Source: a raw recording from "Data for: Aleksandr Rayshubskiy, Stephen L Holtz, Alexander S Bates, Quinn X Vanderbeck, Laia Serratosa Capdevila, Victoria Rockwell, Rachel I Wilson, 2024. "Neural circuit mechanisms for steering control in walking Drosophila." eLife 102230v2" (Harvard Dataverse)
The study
The paper concerns neural control of steering in walking Drosophila. This part of the deposit holds 177 volumetric two-photon trials of the central complex, from four experimental and four control flies. Pump puffs (presumably ATP) were apparently meant to activate P-EN1 neurons through the channel P2X2 while E-PG compass neurons were imaged; controls apparently lack the P-EN1 driver. All of this is inferred from file names.

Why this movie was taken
It is one trial from experimental fly 22, not chosen for its content. Top: green is channel 1 (inferred GCaMP6f in E-PG neurons), magenta is the red detector (source unknown). Bottom: green dF/F of the same field, black-red-yellow-white for 0 to 1.3; F is each pixel's 20th percentile. 250 frames, 0.2421 s each, 0 to 60.5 s. Inferred puffs at 3.5, 17.2, 25.2 and 46.9 s; substance, dose and site unrecorded. Each frame averages 3 volumes of 16 planes, so depths overlap. Smoothed, no motion correction: brain movement can change dF/F, and mottling in dim recordings is mostly noise. Neuropil, orientation and scale are not given; walking is not shown.

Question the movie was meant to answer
Does the green signal change over the trial, where, and does any change relate to the puff times?

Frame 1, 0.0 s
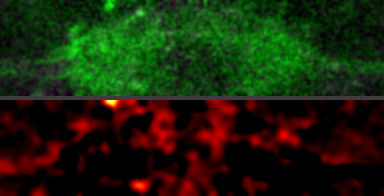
The imaged cells are inferred to be E-PG compass neurons, whose GCaMP6f brightens as calcium rises during activity. In work from other flies, E-PGs hold a local "bump" of activity that tracks heading, with recurrent excitation sustaining it and broad inhibition confining it. E-PG axons carry this signal from the ellipsoid body to the protocerebral bridge, where they drive P-EN neurons. P-EN1 cells also receive turning signals and project back to the ellipsoid body with an angular offset, pushing the bump around as the fly turns. The experiment presumably uses ATP to open P2X2, a cation channel, in P-EN1 cells, asking whether forcing them active relocates E-PG activity.

At 0 s, before the first inferred puff at 3.5 s, the E-PG arbors show only resting-level fluorescence. They form a broad arch, stronger in its two flanks and weaker in the lower middle; this could be bridge or another central complex neuropil, and the frame does not settle which. No coherent bump stands out: dF/F is low and patchy, also outside the arch, as expected from noise. The strongest spot coincides with a small bright structure at the upper margin, perhaps a neurite or cell body, but one frame cannot separate calcium from movement.

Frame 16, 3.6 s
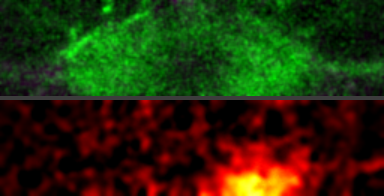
E-PG calcium has risen sharply in one flank of the arch, at about the time of the first inferred puff (3.5 s). Through 2.9 s this region stayed at the patchy noise level. By 3.6 s its dF/F is near 1, roughly double its baseline, and the raw GCaMP signal has brightened there too. The active patch is compact, fades toward the crest and is cut off by the field edge, while the opposite flank shows no comparable rise. The fine process bordering that quiet flank holds its place, so a large brain shift is an unlikely cause.

Probably, P2X2 current depolarized P-EN1 cells, which excited a subset of E-PGs, with inhibition confining the activity. A puff-pressure artifact, or a spontaneous bump from a turn, remains possible; one coincidence cannot decide.

The upper-margin spot at 0 s now looks more like movement: its dF/F faded as the structure drifted slightly.

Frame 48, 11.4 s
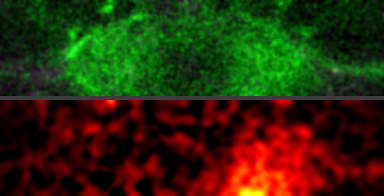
The E-PGs in the active flank never fall quiet for long after the first rise, and their calcium climbs again without a puff. It peaks at 3.9-4.1 s, halves by about 5 s and partly recovers at 5.3-5.8 s. At 6.6 s the strongest signal lies at the cut-off edge between the flanks, so active E-PGs probably shifted there briefly. Only at 7.5 s is the flank nearly at noise. By 8.0 s dF/F at its edge is back near 0.5, and it builds over three seconds to about 0.8 at 10.9 s. By 11.4 s activity reaches farther up the flank toward the crest; the opposite flank stays flat.

This weakens my P-EN1 explanation for the first rise: these E-PGs can approach the same calcium with no recorded puff. Yet the first rise was complete within one or two frames, whereas this one is gradual. Probably a bump lingered and wandered here or just beyond the field; in other flies, turning moves it. The brain jolts briefly at 9.7 s but returns within half a second, so displacement cannot explain a rise lasting seconds.

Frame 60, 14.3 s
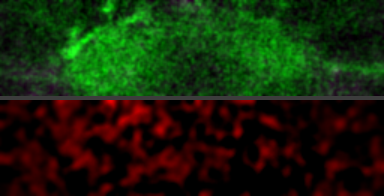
The E-PGs in the active flank have fallen quiet again, with no puff recorded since 3.5 s. Their calcium stays high through 12.1 s, drops to about 0.4 dF/F by 12.6 s, and recovers at 13.6 s to nearly its 11.9 s level. It halves by 13.8 s, then disappears between 14.1 and 14.3 s. The decline is therefore a stuttering one with an abrupt end, and that last step is about as fast as GCaMP6f can report, so firing probably stopped suddenly rather than tapering off.

The quiet flank's landmarks hold their place as the signal goes, which makes a sideways brain shift an unlikely cause. No coherent patch travels over the crest, the opposite flank stays flat, and the edge between the flanks goes dark in the same frame, so I see no relocated bump. The bump either collapsed in place or left through the cut-off edge; without walking data, I cannot choose. This second rise and fall shows that large puff-independent swings occur here, so the response to the 17.2 s puff must be judged against them.

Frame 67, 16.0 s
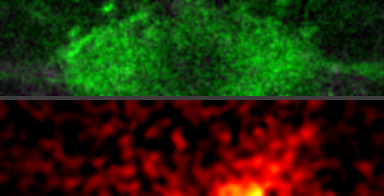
The E-PGs in the previously active flank are firing up again, for the third time and before the 17.2 s puff. Their calcium rises weakly and diffusely through the flank at 14.8-15.1 s, still close to the noise. It then concentrates at the cut-off edge by 15.6 s and climbs quickly there. By 16.0 s dF/F at the edge approaches 1, with a weaker band reaching toward the flank's outer margin, and the raw GCaMP signal brightens there too. The opposite flank stays at noise level and its bordering process barely moves, so calcium is likelier than brain displacement.

Probably recurrent excitation is rebuilding a bump here, or a turn is bringing one back from beyond the edge. The strong focus at the edge fits re-entry, but the diffuse early signal also fits local regrowth. Either way, the coming puff will land on E-PGs that are already active, so high calcium just after 17.2 s would not by itself show a P-EN1 effect; a change in the bump's position or course would be more telling.

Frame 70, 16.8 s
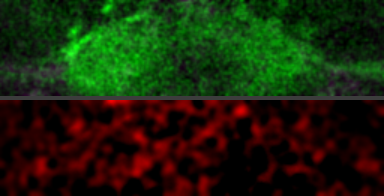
The E-PGs in the active flank fall quiet before the 17.2 s puff, so the third rise does not build into a sustained bump. The bright focus at the cut-off edge breaks up by 16.3 s, its mean signal halving. Weaker, diffuse signal holds through the flank at 16.5 s, when a band also lights along the edge between the flanks. By 16.8 s the flank is at or below baseline while that gap still glows faintly, and by 17.0 s both are dark. The outer part of the opposite flank shows only scattered flicker.

The order, flank first and gap last, hints that the bump left across the cut-off edge toward the middle, though signal this weak also fits simple fading. The loss spans several frames, which GCaMP6f can follow, and the tissue shifts by no more than about a pixel, so calcium remains the better explanation for the rise and the fall. The puff will not meet active cells in this field as the 16.0 s note expected. Instead it approaches a quiet flank, a clearer baseline.

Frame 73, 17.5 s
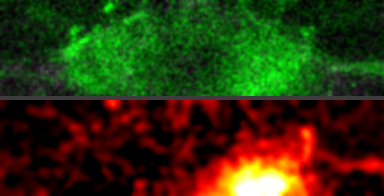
The E-PGs in the previously active flank light up abruptly with the second inferred puff (17.2 s), in their strongest response so far. The flank is quiet at 17.0 s. Calcium starts rising at the cut-off edge by 17.3 s, and by 17.5 s dF/F there exceeds the 1.3 ceiling and grades outward through the flank, with clear GCaMP brightening. The opposite flank stays at noise level.

Probably, P2X2 current drove P-EN1 cells that excite these E-PGs, with recurrent excitation amplifying the response and inhibition keeping it local. A second puff-aligned rise, from a quiet start, restores some of the support the 11.4 s note took from this explanation. However, unprompted rises used the same flank, so location alone is not diagnostic.

The lateral fibre and a thin process on the outer margin also brighten. They may be neurites carrying calcium or structures shifted by puff pressure, but displacement alone poorly explains so strong and broad a rise.

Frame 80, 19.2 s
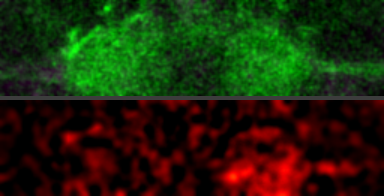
The puff-aligned burst in these E-PGs peaks and subsides where it arose, without a visible bump crossing to the other flank. Their calcium is strongest and most widespread at about 17.7 s, stays high at 18.0 s, then falls by nearly half through 18.5-19.0 s. By 19.0 s it has a slight rebound, less concentrated at the cut-off edge and reaching farther up the flank. By 19.2 s only weak, patchy signal is left, and the opposite flank stays near noise.

Probably the P-EN1 drive faded as ATP cleared or P2X2 desensitized, while recurrent excitation briefly held a weaker bump. The last drop is steep but close to what the sensor allows: a related fast GCaMP halves in about 0.28 s in fly visual neurons (PMC10060165). Landmarks in the tissue hold still through it, so firing probably ended abruptly. The lateral fibre and outer-margin process dim in step with the flank, which favours neurite calcium there. With earlier rises lasting longer without a puff, strength and timing, more than duration, set this response apart.

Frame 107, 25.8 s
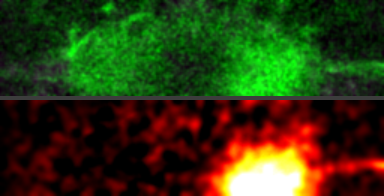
The E-PGs in the previously active flank go silent for several seconds, then fire their most extensive response yet around the third inferred puff (25.2 s). From 20.4 to 24.8 s most of the flank sits at or below its 20th-percentile baseline, so these cells are at their quietest. Meanwhile E-PGs at the cut-off edge between the flanks become active from 21.9 to 23.6 s, with dF/F of about 0.4-0.7, clearly above noise. Probably the bump sat there or just outside the field, and inhibition held the flank down.

That gap goes dark by 24.5 s, then lights first at 25.3 s, one frame ahead of the flank's steep rise. By 25.8 s a broad dome exceeds the 1.3 ceiling at the edge, with strong GCaMP brightening, while the opposite flank stays at noise. All three puffs so far have coincided with a rise here, each faster and stronger than any unprompted one, which strengthens the case for P-EN1 drive. Without a control, a pressure or other non-P-EN1 effect remains possible. The lateral fibre brightens with the flank while tissue landmarks hold still, consistent with neurite calcium.

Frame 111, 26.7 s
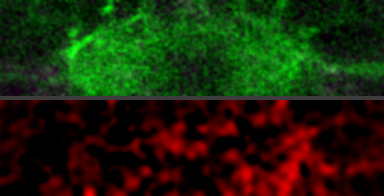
The E-PGs' third puff-aligned response ends about 1.5 s after the puff, without visible activity moving to the opposite flank. Their calcium signal stays above the 1.3 ceiling through 26.0 s. By 26.2 s the active area shrinks toward the cut-off edge, roughly halves by 26.5 s and is weak by 26.7 s, with only faint patches along the outer flank. Unlike after the second puff, no plateau lingers, so recurrent excitation apparently did not sustain a bump here.

Probably P-EN1 drive ended and inhibition silenced these cells, or the bump left through the edge; shrinkage toward the edge fits departure, but also simple fading of a signal strongest there. The fall, stepwise over about three frames, is close to the clearance rate of a fast GCaMP, and tissue landmarks stay in place, so it probably reflects a prompt stop in firing rather than movement. The outer-margin process peaks at 26.0 s and briefly outlasts most of the flank signal, which suggests neurite calcium.

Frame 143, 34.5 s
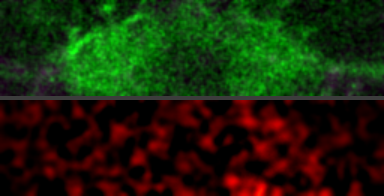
The E-PGs light the usual flank again without a puff, about five seconds after the third burst, and activity then appears between the flanks. Their weak, patchy signal fades by 27.9 s and the flank dips below baseline at 28.4 s. From 29.6 s it rises across the middle and edge of the flank to about 0.4 dF/F at 29.9-30.1 s, with GCaMP brightening, and is gone by 30.9 s. Calcium then rises at the cut-off edge between the flanks, to about 0.7 at 31.1-31.3 s, touching the inner part of the opposite flank, and again at 32.3-32.6 s, while the usual flank is at or below baseline.

The sequence suggests a bump that slid from the flank across the edge toward the middle, as a turn does in other flies, though two separate groups firing in turn would look similar. The brain jolts briefly at 28.9 s but settles before the rise, and tissue landmarks then stay put. By 34.5 s only a modest focus remains at the usual flank's edge.

These cells are thus restless between puffs, but this rise is well below the puff-aligned ones.

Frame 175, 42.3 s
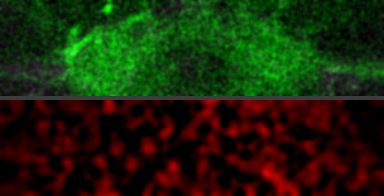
The E-PGs stay well below their puff-aligned levels, with no inferred puff in the interval, but they are not silent. The usual flank lights faintly at 35.0 s and is near baseline from 35.2 to 36.0 s, so the focus at its edge did not grow into a bump. At 37.2 s a weak band spans the crest and the usual flank. Two clearer rises follow: at 40.8 s dF/F reaches about 0.4 across the flank and is lost within a frame, and at 41.5-41.8 s it returns at about 0.3-0.4 before breaking into small patches by 42.0-42.3 s.

These brief, weak rises fit excitation that inhibition or insufficient recurrent drive kept from growing, or a bump brushing past beyond the cut-off edge. Tissue landmarks barely move, so displacement is a poor explanation.

No strong, abrupt burst like those at the last two puffs appears in this long puff-free stretch, which makes chance alignment of those bursts less likely. The 46.9 s puff will test that.

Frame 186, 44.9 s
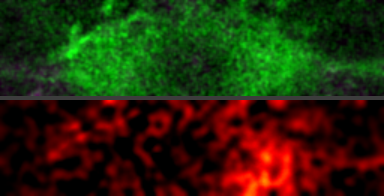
The E-PGs in the usual flank become active again without a puff, two seconds before the one inferred at 46.9 s. This flank is near baseline at 42.8 s. Signal meanwhile builds at the cut-off edge in the gap between the flanks, to about 0.5 dF/F at 44.0-44.2 s. By 44.9 s calcium has risen abruptly through much of the flank, locally to about 0.5-0.7 with visible GCaMP brightening, while the gap has dimmed to half. The rise is far below the last two puff-aligned responses.

This handover probably reflects a bump moving from E-PG arbors at or beyond the edge into the flank, perhaps during a turn; local growth through recurrent excitation is less likely, since the gap fades as the flank lights. The process beside the opposite flank brightens at 44.5 s with a shift of about one pixel, too small and local to explain the broad rise.

The next puff may therefore meet active cells, and timing alone again becomes weaker evidence for P-EN1 drive.

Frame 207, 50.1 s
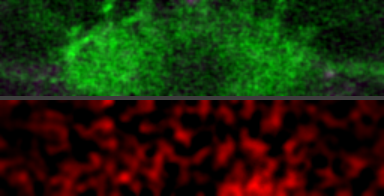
The E-PGs give a fourth puff-aligned burst on top of fading unprompted activity. That activity shifts off the cut-off edge into the middle and outer flank by 45.7 s, then weakens and, by 46.7 s, lies mostly along the edge again. The puff thus meets weakly active cells. Calcium starts up at the edge at 47.1 s and by 47.4 s exceeds the 1.3 ceiling in a compact focus there, with clear GCaMP brightening.

The burst centres where the remnant already lay, so it shows amplification rather than a clear relocation. What sets it apart is the jump of about 0.7 dF/F within one frame, larger than any unprompted step so far: probably P-EN1 drive excited these E-PGs and others beyond the edge. A turn-driven bump or puff pressure remains possible. The outer-margin process and lateral fibre brighten too, consistent with neurite calcium.

The peak is over by 48.1 s, but a weaker signal of about 0.4-0.5 lingers near the edge until 49.6 s and fades to a faint band by 50.1 s, as if recurrent excitation briefly held a bump. The opposite flank stays near noise, so no bump visibly crosses.

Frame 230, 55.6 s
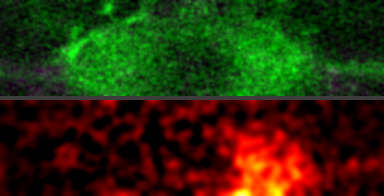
The E-PGs in the usual flank keep switching on and off, and end the interval with another large, broad calcium rise, with no puff recorded since 46.9 s. Their signal flares at 50.3-50.5 s, to about 0.5 dF/F at the edge, and falls below baseline at 51.3-51.5 s. It returns within a frame at 51.8 s, persists unevenly to 53.2 s and sinks to near noise at 53.7 s. It spreads through the flank at 54.2 s and, after a dip at 55.4 s, jumps by 55.6 s to local values of about 0.9 at the edge and 0.5-0.7 over much of the flank, with GCaMP brightening. The opposite flank stays at noise and tissue landmarks barely move, so displacement is an unlikely cause.

With almost nine seconds since the puff and quiet moments between, direct P2X2 drive is improbable. More likely, recurrent excitation repeatedly regrew a bump, or turns swept one in and out past the edge. These rises can be abrupt too, but their single-frame steps, at most about 0.45, are smaller than the 0.7-0.8 at the puffs, and none reaches the 1.3 ceiling. Step size and strength therefore still favour a puff effect; location does not.

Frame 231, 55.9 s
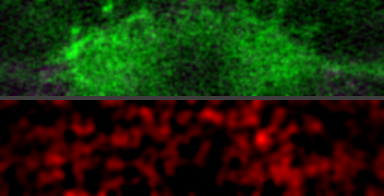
The E-PGs lose their unprompted activity as soon as it becomes strong, so this peak does not settle into a sustained bump. Within one frame interval, dF/F across the usual flank falls from about 0.5-0.9 to roughly 0.1-0.3, and GCaMP fluorescence dims at the cut-off edge. Only a small mid-flank spot and a weak outer patch remain, little above the noise. The opposite flank gains no coherent signal, so no bump has visibly crossed, and the gap between the flanks darkens too.

Probably inhibition or lost recurrent drive silenced these cells, or the bump left through the edge. So broad a loss in about a quarter second is near the fastest a GCaMP of this kind can report, which implies that firing stopped almost at once. Landmarks in both detectors keep their place and the opposite flank stays bright, so sideways movement and general dimming are unlikely; a slight depth shift confined to this flank cannot be excluded.

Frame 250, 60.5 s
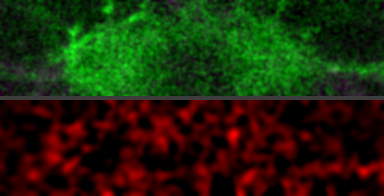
The E-PGs in the usual flank make two more unprompted rises, then end the trial near rest. A brief one at the edge at 56.9 s is gone by 57.3 s. Calcium then climbs again from 57.6 s, peaks at 58.8 s with dF/F of about 0.4-0.5 through the flank, nearly 12 s after the last puff, and holds until 59.5 s before flickering out. Probably recurrent excitation briefly rebuilt a weak bump, or one brushed past the edge. A lone patch in the opposite flank at 59.8 s is too small and brief to show a bump crossing.

At 60.5 s the lateral fibre shows weak dF/F while the flank is quiet, so it does not report this flank alone. Over the trial, however, it rises and falls with the flank while its counterpart on the other side does not, which favours neurite calcium.

Overall, E-PG calcium changes repeatedly in one flank. All four puffs coincided with rises there, each more abrupt and stronger at its peak than any unprompted one. This suggests a puff effect, but attributing it to P-EN1 needs the driverless controls.

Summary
E-PG neurons, inferred here from their GCaMP6f, encode heading in other flies as a local activity bump. Recurrent excitation sustains it, inhibition confines it, and P-EN neurons, which excite E-PGs (PMC5440168), shift it during turns.

In this trial the E-PGs start near rest, then one flank of the arch repeatedly gains and loses calcium while the other shows no broad rise. The flank brightens at each inferred puff: near 1 dF/F at 3.6 s, peaking at 3.9-4.1 s, and above the 1.3 ceiling at 17.5-18.0, 25.8-26.2 and 47.4-47.6 s. The main bursts subside within about one to two seconds. The same flank also rises without a puff at about 8-14, 15-16.5, 29.6-30.4, 40.8-41.8, 44.9-45.7 and, intermittently, 50.3-59.5 s, reaching at most about 1. It falls below baseline at 19.4-25.0 s and ends near rest.

Activity also appears between the flanks at the cut-off edge (6.6, 21.9-23.6, 31.1-32.6, 43.5-44.2 s), mostly when the flank is weak. Probably a bump moves along or beyond the edge, as turns cause in other flies, and P-EN1 drive adds strong, brief excitation. No bump is seen to cross fully to the opposite flank.

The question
Yes for the change and its place; probably yes for the puffs. E-PG calcium changes almost entirely in one flank, strongest at its cut-off edge; the 25.8 s frame shows this best, with raw GCaMP brightening alongside dF/F. All four puffs are followed within about half a second by a rise, with steps of 0.7-0.8 dF/F in one frame against at most about 0.45 without a puff, and each peak exceeds every unprompted one. Shifting the puff times along the trial almost never gives as strong an average step. Smaller unprompted rises use the same flank, so location is not diagnostic. Sideways brain movement is small except at the start and briefly at 9.7 and 28.9 s, and explains none of the bursts or their falls; a depth shift is harder to exclude. In two driverless control trials, E-PG calcium also fluctuated but was not consistently locked to the puffs, whereas another experimental fly responded clearly. This favours P-EN1 drive, but two control trials and no walking data cannot prove it.

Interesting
1. The opposite flank never joins in broadly, with or without puffs. The bump may occupy a narrow range of headings, or indicator expression or tissue health may differ between sides. I am confident of the asymmetry, not its cause. Imaging the whole neuropil while rotating a visual cue would show whether the silent flank can respond.

2. Activity passes between flank and gap: flank then gap at 30-31 s, gap then flank at 44-45 s. This looks like a bump moving along arbors partly outside the field. Confidence is moderate. Recording walking with the whole neuropil in view would show whether these handovers match turns.

3. The flank sat at or below baseline for over five seconds after the second burst, and briefly again at about 28.4 s after the third, but not soon after the first or fourth. Strong drive may recruit lasting inhibition, or the bump may have moved away; activity in the gap at 21.9-23.6 s favours the second. Confidence is low. Full-field imaging with varied doses, while weakening ring-neuron inhibition, could separate these.

